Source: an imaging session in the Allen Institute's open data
# A motor cortex neuron that earned water by riding a slow rhythm

A mouse was given control of a water port through one neuron in its motor cortex, and it won 73 of 90 trials. That looks like skill. But the neuron was already producing what the task required before the task began. Waves of activity passed through the surrounding tissue, typically about 1.6 seconds apart, and on roughly half of them the neuron fired a large burst. One or two bursts were enough to bring the water.

The same rhythm showed up in the mouse's tongue, which tapped the empty port in time with the waves. Real drinking silenced the neuron almost completely. And when the cell became more active halfway through the session, it did so by firing longer trains of bursts, which delayed the next chance of water.

## The circuit and the task

The cells lie 125 micrometres deep in primary motor cortex, in upper layer 2/3, where excitatory neurons combine input from other cortical areas and the thalamus and pass it to deeper output layers. The mouse was a five-month-old female whose excitatory neurons made the slow calcium indicator GCaMP6s. Twenty-two hand-picked sites were imaged about 19 times a second in a field 0.8 mm wide. One was the conditioned neuron, which drove the port. One dim site partly echoed it, may be one of its branches, and is set aside. The other 20 are called neighbours here, although their distances are unknown.

Each trial began with a tone. Whenever the conditioned neuron's fluorescence exceeded a fixed threshold, the port stepped towards the mouse, after a delay of about 0.4 seconds. If it covered 6 mm within 10 seconds, a lick released water. After every trial a blue light came on for typically 2.5 seconds, and for longer when the previous trial had been long. It is logged as photostimulation, but whether it acted directly on the brain is not recorded. The next trial could not start until the neuron had stayed below threshold for half a second, and after a success the port remained at the mouth until then.

The task lasted 25 minutes, with four minutes of rest before it and three five-minute blocks of light pulses after it. The light leaked into the images as a step of about 20%, which was subtracted, and its edges confirm that behaviour and imaging agree to about one frame. Seven detector blackouts late in the task, 3% of its length, are left out.

In other work with this task, mice raised the conditioned neuron's activity within tens of trials, about 2.2-fold by trial 40, while most surrounding cells changed little (Daie and colleagues, bioRxiv, 2026). The measurements below all come from one session in one mouse, whose earlier training is not known.

## The neuron bursts on the crest of a shared wave

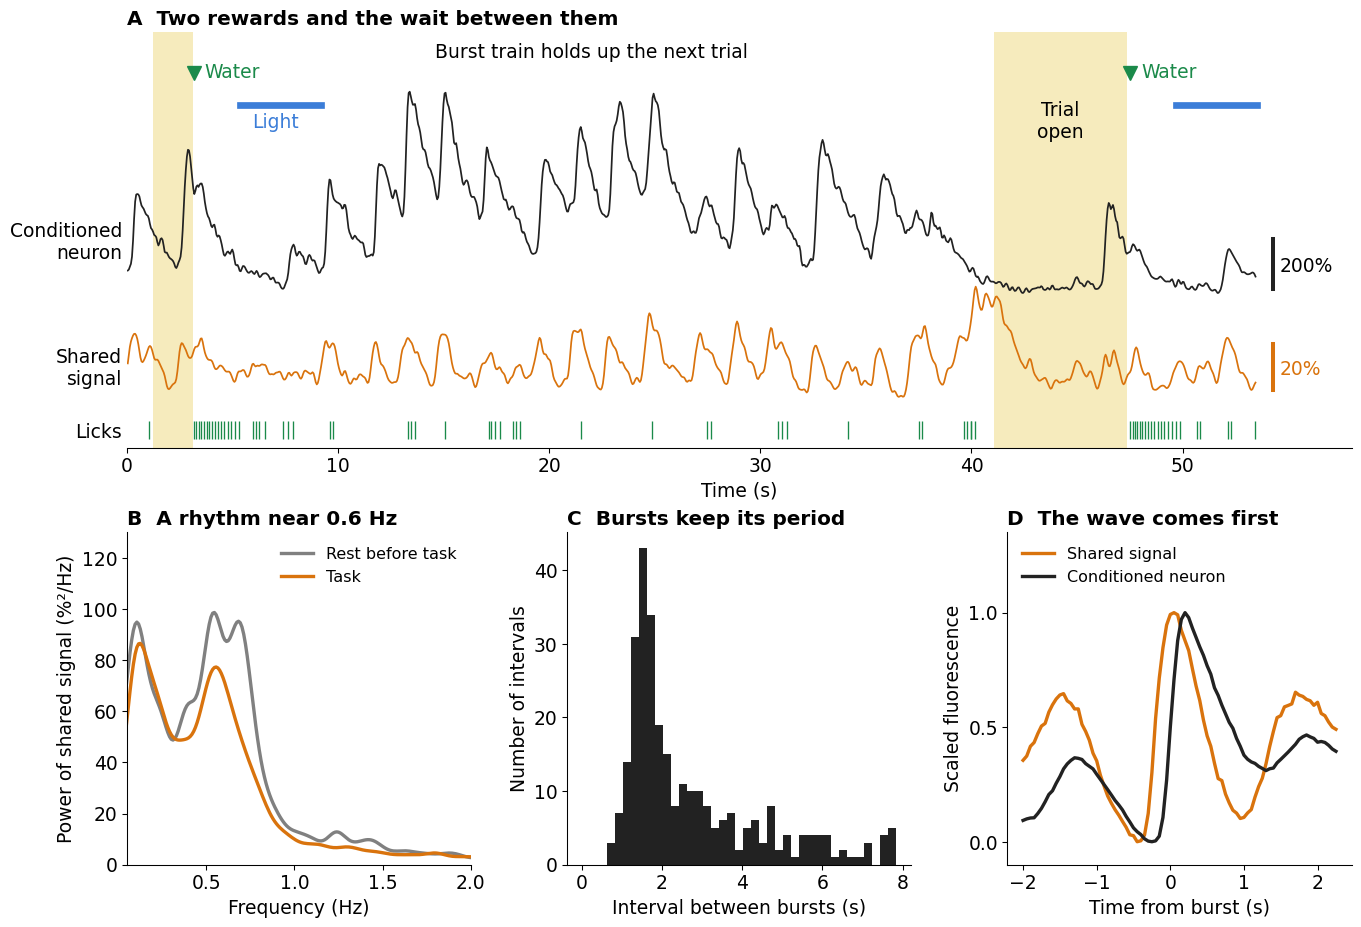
The fluorescence common to the neighbours, here called the shared signal, rose and fell at about 0.6 Hz. Panel A shows it during one of the longest waits between trials. The rhythm was present at rest, during the task and in all three later blocks, with peak frequencies of 0.53 to 0.67 Hz. It sometimes skipped beats, so the task held about 28 clear waves a minute. All 20 neighbours brightened together, by 5 to 23% from trough to crest on waves that carried a burst. Even sites with almost no large transients of their own took part. Much of the wave therefore probably comes from neuropil, the mesh of axons and dendrites around the cell bodies.

The conditioned neuron produced 344 bursts during the task. A burst here is an abrupt calcium rise, presumably several spikes. Bursts often came in trains, with a preferred interval of about 1.6 seconds, and 94% fell in the half of the cycle around the wave's crest. Their phase locking was 0.79 on a scale from 0 to 1, whereas time-shifted copies never exceeded 0.16. The neighbours were far quieter, with a median of 0.7 large transients a minute against ten for the conditioned neuron by the same criterion. Their transients favoured the same half of the cycle, though less strictly (71%).

The neuron appears to follow the wave. The shared signal reached half its height 0.2 seconds before the burst did, and the rhythm continued in weaker form while the cell was silent. The bursts were about 14 times larger than the wave, too large to be stray neuropil light. Nor does tissue movement explain the rhythm. Displacement in step with it was under 0.1 micrometre and accounted for 0.3% of its variance, although position was sampled only about once a second.

The likely mechanism is a rhythmic drive delivered to the whole patch, with this unusually active cell sitting close enough to threshold to fire on many cycles.

## The tongue keeps the same time

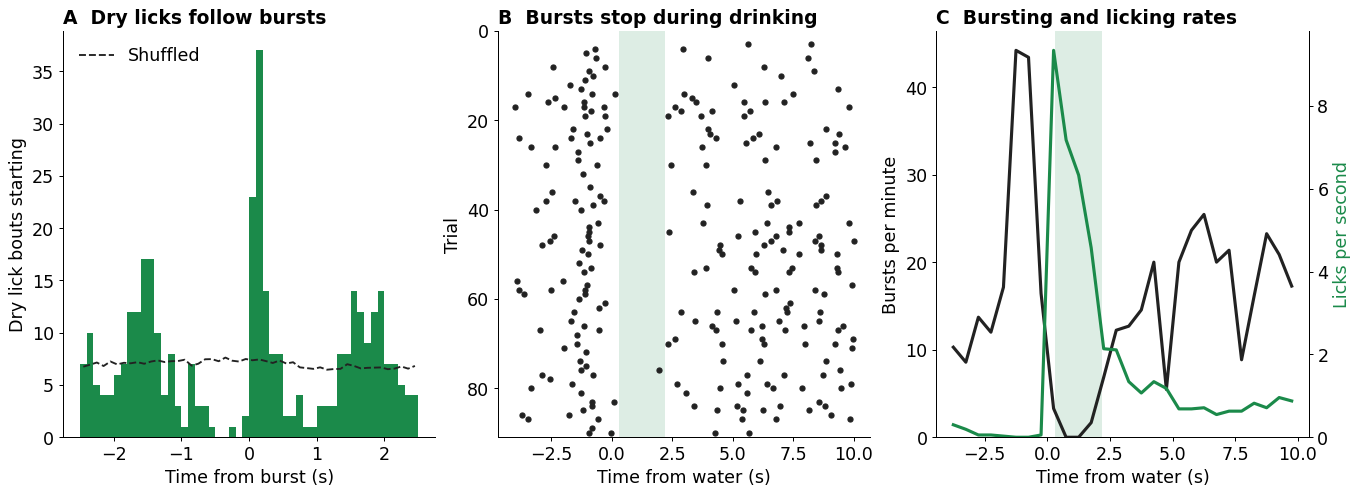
After finishing its water, the mouse kept touching the parked port in short bouts, typically of two licks. These dry licks earned nothing, and the neuron could not move the port at that time. Yet the two were tightly linked (panel A). Of 222 bouts, 37% began in the 0.4 seconds after a burst, against 13% when lick times were shuffled within the same waiting periods. Only three bouts began in the 0.4 seconds before a burst. The typical lag from burst to tongue contact was 0.16 seconds, and further peaks of licking appeared one cycle earlier and one cycle later.

The neuron is not simply a command to lick. With the port in reach, only 42% of its bursts were followed promptly by a contact, and those bursts were no larger than the rest. Conversely, 116 bouts had no burst nearby. These still tended to fall on a rise in the shared signal, about half as large (phase locking 0.37). Licking itself may cause much of that rise, because their locking to the rhythm that preceded contact was only 0.2, barely above chance.

Wave, burst and lick probably have a common cause. My guess is a repeated action, such as a mouth movement or shift of posture every second or two, which sometimes carries the tongue as far as the port. The tongue must start moving before it touches anything, so the burst need not precede the movement itself. Movement-related activity is known to be widespread in the mouse brain. The face was filmed for part of the session, but the video was not available to test this guess.

## Drinking switches the neuron off

A cell that accompanies dry licks might be expected to fire hardest during drinking, when the mouse licks seven times a second for about two seconds. It did the opposite (panels B and C). Between 0.3 and 2.2 seconds after water, across all 73 rewards, it produced one burst. Its average rate predicts about 33.

This pause was more than recovery from the burst that had won the trial. When the mouse collected its water promptly, the winning burst was followed by another within the next cycle or so (1.1 to 3 seconds) on 4 of 64 occasions. Unrewarded bursts had such a successor 70% of the time, or 67% for those that opened a train. The light cannot have started the pause, because it came on only 2.2 seconds after water. The port's arrival was not sufficient either: on five of nine trials in which the mouse was slow to collect, the cell burst again while the port stood waiting.

The shared rhythm also weakened, to about 60% of its usual amplitude. The first burst returned a median of five seconds after water. The neuron thus separates two behaviours that use the same tongue, occasional probing and sustained drinking. Drinking probably replaces the action or state that generates the waves, and so withdraws the cell's drive. Local inhibition could do the same, but inhibitory cells were not labelled.

## Neighbours brighten at water but not at the tone

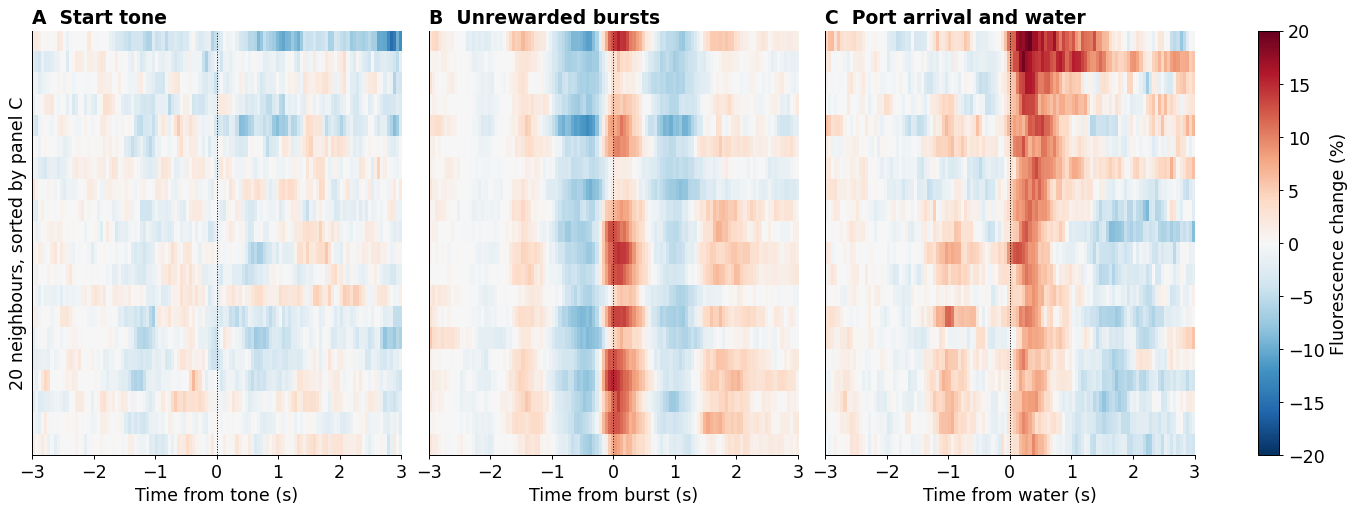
No recorded site brightened detectably after the start tone, and one dimmed slightly (panel A). This differs from the published account of the task, in which many neurons responded, although a small hand-picked sample could easily miss them.

The end of a successful trial was another matter (panel C). As the conditioned neuron fell silent, about half of the 20 neighbours brightened reliably. Four still did so once the shared signal was discounted. Those four rose by 9 to 16% over the first second, peaked together about 0.3 seconds after water, and responded on both odd and even trials. Their response did not fade over the session. Another site rose by about 10% on a typical trial but by more than 50% after one reward in five. A few other neighbours dipped below baseline late in drinking.

The reward response was not just one more wave (panel B). Each event had its own repeatable pattern of strong and weak sites, with correlations between independent halves of the data of 0.96 for the wave and 0.66 for reward. The two patterns did not resemble each other (−0.32, not significant). This suggests two sources of drive that reach the patch unevenly. The four reward sites had hardly any large transients, so their signal may come from nearby fibres. Port arrival and the first lick were typically only 0.16 seconds apart, so touch, licking and water cannot be separated as causes.

## Resting activity was already enough to win

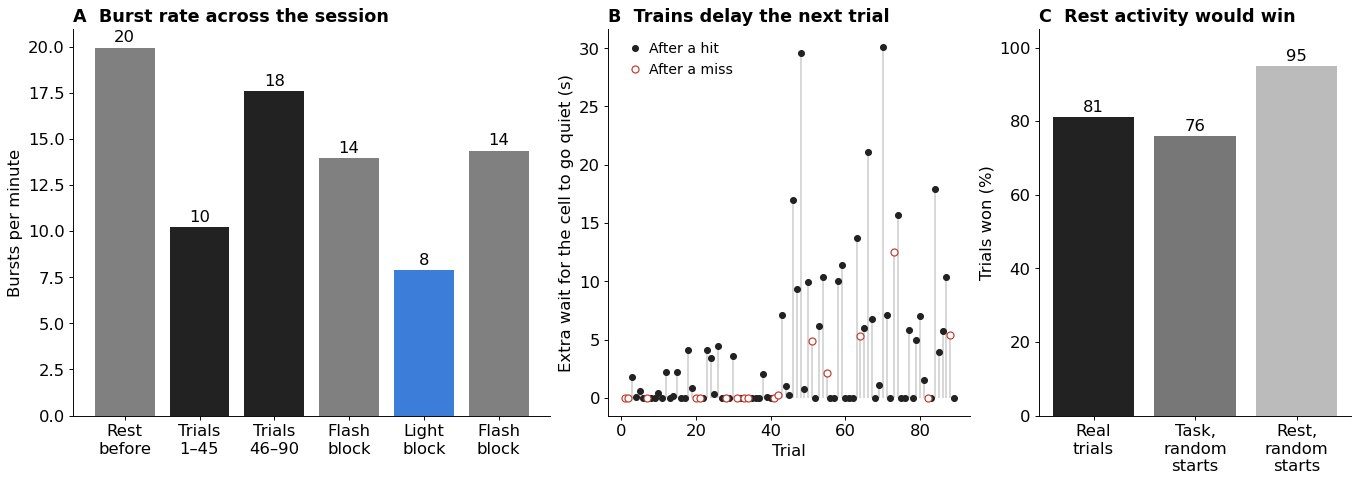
The port was easy for this cell to move. A single burst accounted for 45 of the 73 successes and two bursts for another 24. The port arrived a median of 0.85 seconds after the last burst. In 13 successes that burst had begun just before the tone, too late to hold the trial back, and its lingering fluorescence did the work.

A simple rule that adds up fluorescence above threshold reproduces the outcome of 87 of the 90 trials. Applied to the rest period before the task, with the same requirement for a quiet start, it wins 95% of imaginary trials (panel C), or 89% with a stiffer port. Applied to task activity at arbitrary starting times, it wins 76%, and it does about as well on the first and last blocks after the task. The mouse actually won 81%. Timing relative to the tone therefore added little. Indeed, the first second after the tone held only about six bursts a minute, against 10 to 13 later in the trial.

The rest figure comes from less than four minutes of activity, and the cell may have been chosen because it was lively then. Even so, the high success rate is no evidence that the mouse had learned to control this neuron. A cell that bursts this often, read through an indicator that takes about a second to decay, meets the requirement unaided.

## Longer trains delayed the next trial

The neuron did change. It fired 20 bursts a minute at rest, 10 in the first 45 trials and 18 in the last 45 (panel A). Seen only within the task, that rise resembles conditioning. Seen against rest, it is a recovery from an early dip.

The rhythm itself changed little, from 27 to 29 waves a minute. What changed was the share of waves that recruited the cell, from 33% to 56%. The neuron started firing no more often than before, six or seven times a minute, but once started it kept going. The average run of bursts less than three seconds apart doubled from 1.5 to 3 bursts, compared with 2.5 at rest. Single bursts grew by only about 15%. Optical drift is an unlikely cause, since the tissue's average position moved less than a micrometre between halves and the neighbours brightened by only about 5%.

Longer trains earn little, because the first burst or two ends the trial. While a trial was open, bursts went from 9 to 11 a minute, a ratio of 1.2 (95% interval 0.8 to 1.8). Outside trials they went from 11 to 20, a ratio of 1.8 (1.4 to 2.4). This does not mean that the cell came to favour the waiting period. A trial cannot start during a train, and the same rules applied to its activity in shuffled order give nearly the same ratios, 1.2 and 1.7.

The cost appeared abruptly (panel B). In the first 42 trials the neuron never delayed the next start by more than five seconds. It did so after 24 of the next 47, for up to 30 seconds. Long trains followed misses as well as successes, so they needed neither water nor a port within reach. Successes rose from 34 to 39 of 45 between halves. Meanwhile income fell from 3.3 to 2.7 rewards a minute, mostly through these waits and partly because the light lengthened with them. Both differences are compatible with chance.

Whether the change was specific to this cell is uncertain. Relative to its own variability, its mean activity rose more than that of any neighbour, by 0.52 standard deviations against a median of 0.09. However, the neighbours' large transients also became 1.6 times more frequent, close to its own 1.7-fold rise. Reward may have strengthened the action behind the bursts without tying it to the tone. A general change in arousal or restlessness would fit equally well. The face cameras began recording at trial 40, just before the change, so a disturbance at the rig is also possible.

## Light had no clear effect on bursting

Trains often began near the end of the post-trial light, which suggests a rebound. The evidence for one is weak. The second after the light went off held 31 bursts, against 23 expected when light durations were swapped between trials. This marginal excess shrank when only large bursts were counted. Recovery from drinking probably explains most of the impression.

After the task, the first and third blocks delivered what the records call a masking flash, for about 2.5 seconds roughly every 13. Flashes neither suppressed the neuron nor left a rebound. It fired 38 bursts during them, 24 in equal periods just before and 21 just after, and the excess came almost entirely from the last block.

The middle block was apparently a test of stimulation light, and the detector was dark during each pulse. Between pulses the neuron fired 8 bursts a minute, compared with 14 across both flanking blocks (13 between their flashes). For a cell that fires in trains, that gap is at the edge of chance. The shared rhythm kept its strength. The mouse had received injections a month earlier, but their contents are not recorded. With only one such block, and a cell whose rate also halved early in the task, the dip cannot be credited to the light.

## What the rhythm might be

One alternative to a repeated action deserves weight. Some mouse lines that make GCaMP6 show brief, widespread epileptiform discharges at about 0.1 to 0.5 Hz, strongest in somatosensory, motor and frontal cortex. These were reported mostly in a related line, and occasionally with the indicator gene used here under a different driver (Steinmetz and colleagues, eNeuro, 2017). The waves in this mouse, at about 28 a minute, lie at the top of that range. Their link to voluntary-looking licks and their weakening during drinking make me favour a behavioural origin, but neither excludes abnormal discharges. Electrical recording and face video would be needed to decide.

On either reading, the neuron's output appears to have had two controls. A shared rhythm set the moments at which it was likely to fire, and something slower set how many of those moments it used. Over this session it was mainly the second that changed. An interface attached to such a cell partly reads out the state of the surrounding circuit, and can pay the animal well without any demonstrable learning.

